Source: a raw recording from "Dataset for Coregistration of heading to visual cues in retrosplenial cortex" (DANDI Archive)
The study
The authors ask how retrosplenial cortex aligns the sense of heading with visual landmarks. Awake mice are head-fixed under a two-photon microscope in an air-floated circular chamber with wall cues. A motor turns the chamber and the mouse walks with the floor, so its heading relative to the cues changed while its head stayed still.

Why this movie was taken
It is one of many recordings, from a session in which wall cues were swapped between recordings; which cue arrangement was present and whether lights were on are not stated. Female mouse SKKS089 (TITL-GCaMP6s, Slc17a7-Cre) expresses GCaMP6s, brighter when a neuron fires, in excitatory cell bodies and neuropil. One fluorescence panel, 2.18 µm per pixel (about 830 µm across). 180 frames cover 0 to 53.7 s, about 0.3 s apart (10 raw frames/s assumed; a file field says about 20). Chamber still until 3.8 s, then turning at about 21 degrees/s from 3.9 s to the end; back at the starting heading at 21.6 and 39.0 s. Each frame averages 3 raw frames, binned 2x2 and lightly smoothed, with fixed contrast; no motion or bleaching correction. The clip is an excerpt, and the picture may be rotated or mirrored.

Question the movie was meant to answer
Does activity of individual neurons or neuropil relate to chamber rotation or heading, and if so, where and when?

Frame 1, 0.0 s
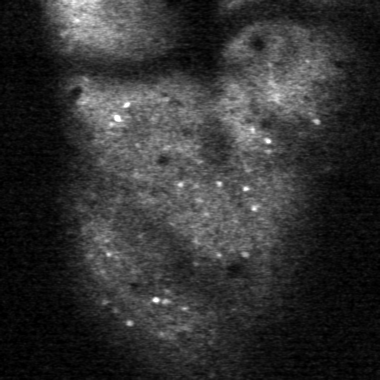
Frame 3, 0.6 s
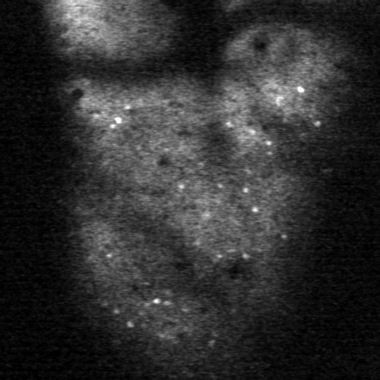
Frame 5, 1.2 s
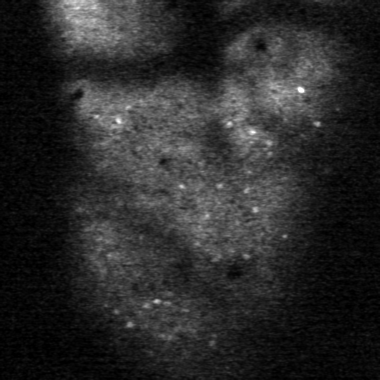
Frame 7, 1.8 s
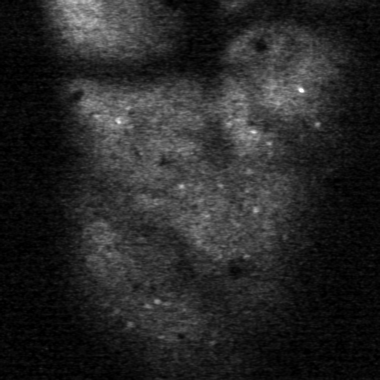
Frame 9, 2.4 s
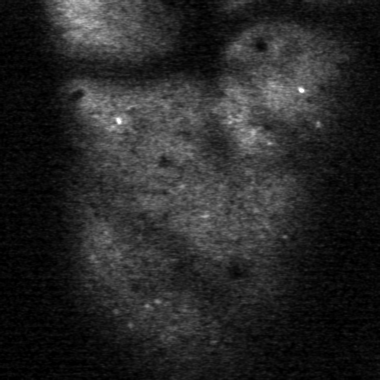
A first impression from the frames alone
One set of structures drops out as the first turn-related group appears, before the first lateral lurch. Seen: the kymograph shows a thin streak from about 2.4 s to about 7.4 s that ends before the 8.1 s jump. The lower mid-field cell is distinct at 3.0-6.0 s and weak at 7.5 s. The patch-edge cell is visible at 3.0-4.5 s and gone by 7.5 s. At 7.5 s the upper-edge, gap, band-edge and lower-left cells are bright instead. The notes credited spiking for the new group because it preceded lateral displacement. Inference: near-synchronous loss of one set and gain of another could also be a depth shift that starts before the lateral jump, as when a mouse braces or arches. A true switch between ensembles when passive carriage turns into stepping is the more exciting alternative. The patch-edge cell shows again at 45.9 s, another trough, which slightly favours depth.

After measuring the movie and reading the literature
Staggered turnover of active brain cells, probably not refocusing
In one recording, as the chamber began turning, 6 of 147 bright spots in a mouse's retrosplenial cortex faded over about two seconds while 24 others lit up at different times before the brain first jolted sideways; ordinary cell activity explains this best, a small focus change cannot be ruled out, and the exchange did not recur at 18 later jolts.

When a floor begins to turn under a head-fixed mouse, retrosplenial neurons may change because of what the animal sees, what it does, or because its brain moves under the lens. The last cannot be settled here: there is no depth stack or red label. The first reader saw one set of structures vanish as another appeared before the first sideways jolt, and leaned slightly towards depth.

The core is there, with corrections. The brain is laterally steady until 7.5 s and lurches about 2 pixels at 7.8-8.1 s. In strictly pre-lurch frames, 24 of 147 structures brighten and 6 dim. The gain is exceptional (0.7% of 140 later windows); as many losses occur in 24%. Of the three named losers, the faint streak and patch-edge cell pass threshold; the lower-mid cell does not, is visible at 7.8 s and returns by 10.5 s. The losses spread over about 5-8 s and the gains mostly over 6.6-8.1 s.

That spread argues against a single refocusing. A shared step time fits the gainers far worse than separate ones (chi2 1829 versus 898) and the losers somewhat worse (320 versus 255). Slow decay beats a step in 4 of 7 fading traces, but not in the other 3. Ten of 21 structures visible beforehand do not change, and five vessel-like holes keep their contrast.

Some evidence points the other way. Background texture declines before the jump, from 0.71 to 0.66, as the gains appear. My texture measure would also miss modest defocus: simulated blur did not lower it. Texture recovers while the clearest losers stay dark, but a few micrometres of axial movement affecting thin structures stays possible.

A repeatable switch between ensembles as carriage becomes stepping is not supported: 0 of 18 later lurches reach half size in either group, and the change does not return at the same headings. In five of five other movies, turnover of this fractional size is common at any time.

The best account, about 70%, is ordinary calcium activity: a few cells fade while many are recruited before the first lurch. Why they fire (arousal, visual motion, preparation to step) is untested, since gait was not recorded, and this is one event in one movie. Opposite-signed neighbours around movement state are published for retrosplenial cortex (PMC7438634), as are movement sequences (PMC5557927). I found no plot or discussion of this onset in the source-paper passages read. Its methods describe X-Y correction; focus artefacts during locomotion are described elsewhere (PMC7318612). Low interest.

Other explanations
1. Small axial movement contributing to some thin or faint losers such as the streak: about 18%, may coexist with activity. For: pre-lurch texture fall equal to roughly 30% replaced texture in my simulation; 3 of 7 traces do not prefer decay. Against: unchanged bright cells and holes, recovery of texture without the losers. Not excluded.

2. One depth step explaining the whole exchange: about 7%. Against: gainers' half-rises spread over 6.6-8.1 s, shared step fits much worse, 10 of 21 structures constant, losers do not track lateral displacement later (r -0.14 to 0.31, mixed sign). Patch-edge returns at 37.8, 40.2-41.1 and 46.5-47.1 s span trough and lurch frames, so they favour neither side.

3. Repeatable ensemble switch from passive carriage to stepping: about 5%. For: 24 gains with 6 losses is matched in 0 of 140 later windows. Against: 0 of 18 later lurches reach half size in either group.

4. Heading tuning of the groups: disfavoured. Change vectors at the same headings one and two turns later correlate 0.01 and 0.22; mean cross-turn reliability -0.14 against a shifted null of 0.03. The 0.22 and the lower-mid cell's return near 22-24 s are weak points in favour.

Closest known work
Nearest: PMC7438634 (opened, passages): two-photon imaging of mouse retrosplenial cortex; neighbouring excitatory neurons are facilitated or suppressed by running, 17.1% negatively correlated with run speed in darkness. Same: neighbours of opposite sign around movement state. Differs: run speed measured, many bouts, treadmill. Left as new: only a single-event description at chamber-turn onset, with movement unmeasured.

PMC5557927 (opened, passages): retrosplenial place cells fire in sequences during movement and not stillness. Same: staggered recruitment. Differs: tied to place and repeated; ours does not repeat.

PMC7318612 (opened, passages): axial shifts of several microns in behaving mice alter synaptic ROIs; somata of about 10 µm change relatively little. Same: the artefact proposed. Differs: synaptic imaging with a vessel-dye depth reference.

PMC8823706 (abstract only): angular head velocity coding, vestibular dominated; here the head is still.

PMC10082791 (opened, passages): source paper, heading tuning.

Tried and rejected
First count with the 7.8 s frame: replaced by the strictly pre-lurch count. Static-texture depth proxy: shows a brief dip only, but the simulation showed it is insensitive to blur and to 20% texture replacement, so its null is not relied on. Hole contrast: flat, also uncalibrated for depth. Sub-regional registration at 6.3-7.5 s: residuals up to 0.25 px, similar to a later trough (up to 0.2 px). Lurch-aligned averaging: no repeat. Same-heading comparison: no repeat. Spatial gradient: none. Five other movies: turnover common. Losers as turn responses: streak visible from about 2.1 s and (305,146) from 2.7 s, before the turn at 3.9 s.

Processing: 3-frame averaging and smoothing blur event times to about 0.3 s and could hide a fast step or within-frame motion; 2x2 binning weakens the 1-2 px streak. They cannot create a 1-2 s spread of onsets. Excerpting limits the movie to one turn onset, so repeatability at turn onset is untested here. Single-plane imaging is what leaves depth open. Local contrast scales with overall brightness, which rose roughly 15% before the lurch; this could lift marginal gainers but cannot cause losses.

